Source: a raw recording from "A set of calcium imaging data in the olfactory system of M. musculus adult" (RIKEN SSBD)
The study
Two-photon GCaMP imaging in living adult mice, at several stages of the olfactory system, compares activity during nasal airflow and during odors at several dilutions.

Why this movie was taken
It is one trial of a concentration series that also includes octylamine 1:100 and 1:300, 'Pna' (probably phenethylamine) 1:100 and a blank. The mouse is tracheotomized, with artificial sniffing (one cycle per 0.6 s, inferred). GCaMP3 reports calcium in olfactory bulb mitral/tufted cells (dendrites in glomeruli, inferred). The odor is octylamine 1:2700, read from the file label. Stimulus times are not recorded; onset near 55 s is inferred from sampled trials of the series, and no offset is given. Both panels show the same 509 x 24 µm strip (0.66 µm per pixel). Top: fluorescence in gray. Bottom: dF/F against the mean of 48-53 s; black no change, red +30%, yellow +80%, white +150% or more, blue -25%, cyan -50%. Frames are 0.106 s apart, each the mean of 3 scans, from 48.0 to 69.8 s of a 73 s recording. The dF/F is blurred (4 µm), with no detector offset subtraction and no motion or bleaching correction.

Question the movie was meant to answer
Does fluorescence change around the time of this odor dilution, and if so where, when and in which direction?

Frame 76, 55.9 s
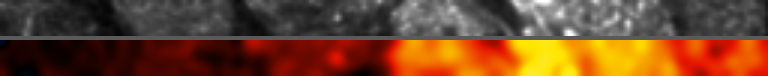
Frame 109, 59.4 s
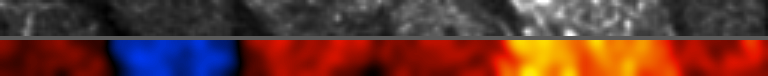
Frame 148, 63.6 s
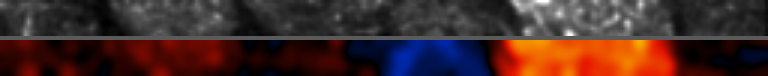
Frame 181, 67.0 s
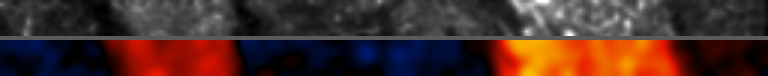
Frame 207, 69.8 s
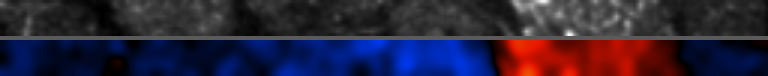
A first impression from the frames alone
The second patch and its two neighbours change in opposite directions on a seconds time scale. Seen: when the second patch is transiently excited (about 55.4 s), the first patch is low and the third is flat. As the second sinks to 20-33% below baseline (59-62 s), the first creeps up to about 24% and the third is tonically raised. When the second recovers and overshoots (64 s onward), the first falls back and the third slips about 6% low. The notes describe each patch separately but never point out this reversal. The shared sniff rhythm is in the same direction in all three, so the slow opposition sits on a common fast drive. Known: periglomerular and short-axon cells couple glomeruli and can inhibit them. Inference: the second patch may exchange inhibition with its neighbours, or release them from it, rather than being a passive target of the strongly driven fifth patch. Independent receptor kinetics that happen to cross over are the main alternative.

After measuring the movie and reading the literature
Neighbouring smell units cross over, coupling unproven
In one mouse smelling weak octylamine, one olfactory relay unit goes from excited to suppressed while its two neighbours brighten and then fade; this opposition appears in 2 of 5 trials and partly reverses in the others, so mutual inhibition is neither shown nor excluded.

No test in this dataset can show a circuit: there is no inhibitory block, no sensory-terminal imaging and no repeat of a dose, and all trials come from one mouse. What can be judged is whether three adjacent patches, probably glomeruli seen as mitral/tufted dendrites, oppose each other consistently. They do so in 2 of 5 trials.

With 1:2700 octylamine, P2 jumps to +32% at 55.5 s, sinks to -15 to -18% by 59-61 s, reaches about -30% near 62 s, and recovers to +10% after 64 s. P1 climbs slowly to +16% and returns to baseline. P3 stays 14-19% up from 56 to 61.5 s, then slips to about -5%; it is already +8% at 55.5 s, not flat. Slow correlations are -0.94 (P1-P2) and -0.88 (P2-P3), and survive leaving out the offset transition (-0.84, -0.97). Within the odor plateau, though, P2 and P3 decline together (+0.72). Movement is at most 0.1 raw pixel and changes end at patch borders; averaging and blurring cannot create the sign change.

At 1:300 both negative correlations return. At 1:100, where exchange predicts a low P1 while P2 is raised, P1 is +36% with P2 +23% (r = +0.91); P3 is slightly low (-6%), as predicted. In the blank, P3 rises 3-11% while P2 stays within 3%. P1 climbs with dose, -4, +4.5, +17, +36%, while P2 shows no inverse order. P2 here correlates with P1 of other trials as well as with its own (-0.91, -0.96), so a shared stimulus clock suffices.

Several measurements go against that reading. P1-P2 is negative in 16 of 20 trial-windows, the most of 15 pairs; shuffled trials match this in 5% of permutations, uncorrected. P2-P3 is negative in 13 of 20 (17%). P2's offset dip trails its neighbours' rise by 0.3-0.85 s in both trials that have a dip; at 1:300 the distant P4 and P6 lead it as strongly. I therefore put separate time courses at 62%, broad inhibition of P2 at 17% and neighbour exchange at 15%.

The fast rhythm is not a fixed common drive: during odor P2's rhythm shrinks to 0.6 of its pre-odor amplitude and differs in phase from P3 by 61 degrees and P1 by 107.

Adapting, facilitating and biphasic courses that differ between glomeruli of one field are published (PMC8059884), as are mixed dose responses, and strong lateral inhibition is reported as scarce. Only this instance is new. The source paper was not available.

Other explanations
Broad (population-wide) inhibition of P2, about 17%. For: at 1:300 near 61-62 s, P1, P3, P4 and P6 all rise and P2 alone dips; derivative correlations are as strong for the distant P4 (-0.84) and P6 (-0.87), lag 0.53 s, as for P3 (-0.75, 0.53 s) and P1 (-0.70, 0.85 s). Against: 1 of 5 trials; in Pna and at 1:100 P2 rises with the offset rises elsewhere. In the main movie the P4 and P6 links are weaker or no stronger (-0.51, -0.68), at lags near the end of the searched range.

Exchange of inhibition, or release, between P2 and P1/P3, about 15%. For: both correlations negative in 2 of 5 trials; P1-P2 negative in 16 of 20 windows, the most of 15 pairs; the lag. Against: P1-P2 +0.91 at 1:100; P3 up with P2 flat in the blank; P1 near +98% while P2 rises to +7-15% in Pna (60-62 s); no consistent residual coupling. No inhibitory cell was imaged or perturbed.

Movement, focus or bleaching, about 3%. For: none was corrected. Against: shifts at most 0.1 raw px, sharp patch borders, change at the odor switch. Pure z-drift is not excluded for P1's few-percent changes.

Other, about 3%. Delivery is a contribution: the blank evokes about +20% in P4 and P5, so a contaminated line or flow change explains part of P3's rise.

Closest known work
Nearest: PMC8059884 (opened), glutamate and calcium imaging of mitral/tufted glomeruli. Same: adapting, facilitating, suppressed and biphasic slow courses that differ between glomeruli of one field; relative levels change through the odor; it finds no widespread surround inhibition and links suppression to reduced excitatory drive, while allowing interglomerular inhibition in a small fraction of glomeruli. Differs: no adjacent trio followed over an octylamine series. Left as new: only this instance.

PMC11908152 (opened in passages): rising, falling and non-monotonic dose responses in mitral/tufted glomeruli, modelled with intra- and interglomerular inhibition. Same: dose dependence differs between glomeruli of one field. Differs: response size over dose, not slow opposition within a trial.

PMC6367436 (opened in passages): strong lateral inhibition is scarce, from about 5% of unorganized surrounding glomeruli on average. It lowers the prior for both adjacent glomeruli being coupled to P2.

PMC4219419 (opened in passages): neighbouring glomeruli often have diverse odor profiles; mitral responses show slow modulation.

PMC3610170 (opened in passages): GCaMP2 imaging of mitral/tufted populations; offset and sniff effects.

PMC7335155 (abstract only): antagonistic odor interactions in sensory neurons. PMC6565375 (abstract only): periglomerular and short-axon cells inhibit each other. PMC4633092 could not be opened.

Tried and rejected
- Slow correlation as evidence of coupling: insufficient. Same-trial pairs of different patches reach -0.88 or below in 3 of 75 cases and cross-trial pairs in 6 of 300; all 3 are P2 with P1 or P3, and the fourth such pair rounds to -0.88.
- Trial-shuffle test: borderline for P1-P2 window signs (5%), negative for the others (10-28%; octylamine only, 50% and 17% of 6 permutations).
- Sniff residual test: no consistent sign; weak, n=14 per trial, but it detects strong co-fluctuation where present (P1-P3 +0.89 at 1:300).
- My earlier statement that P2-P3 depends mainly on the offset step: withdrawn, since r is -0.97 with the transition excluded.
- Motion as the cause: rejected.
- Fast rhythm 'in the same direction': rejected for the odor period.

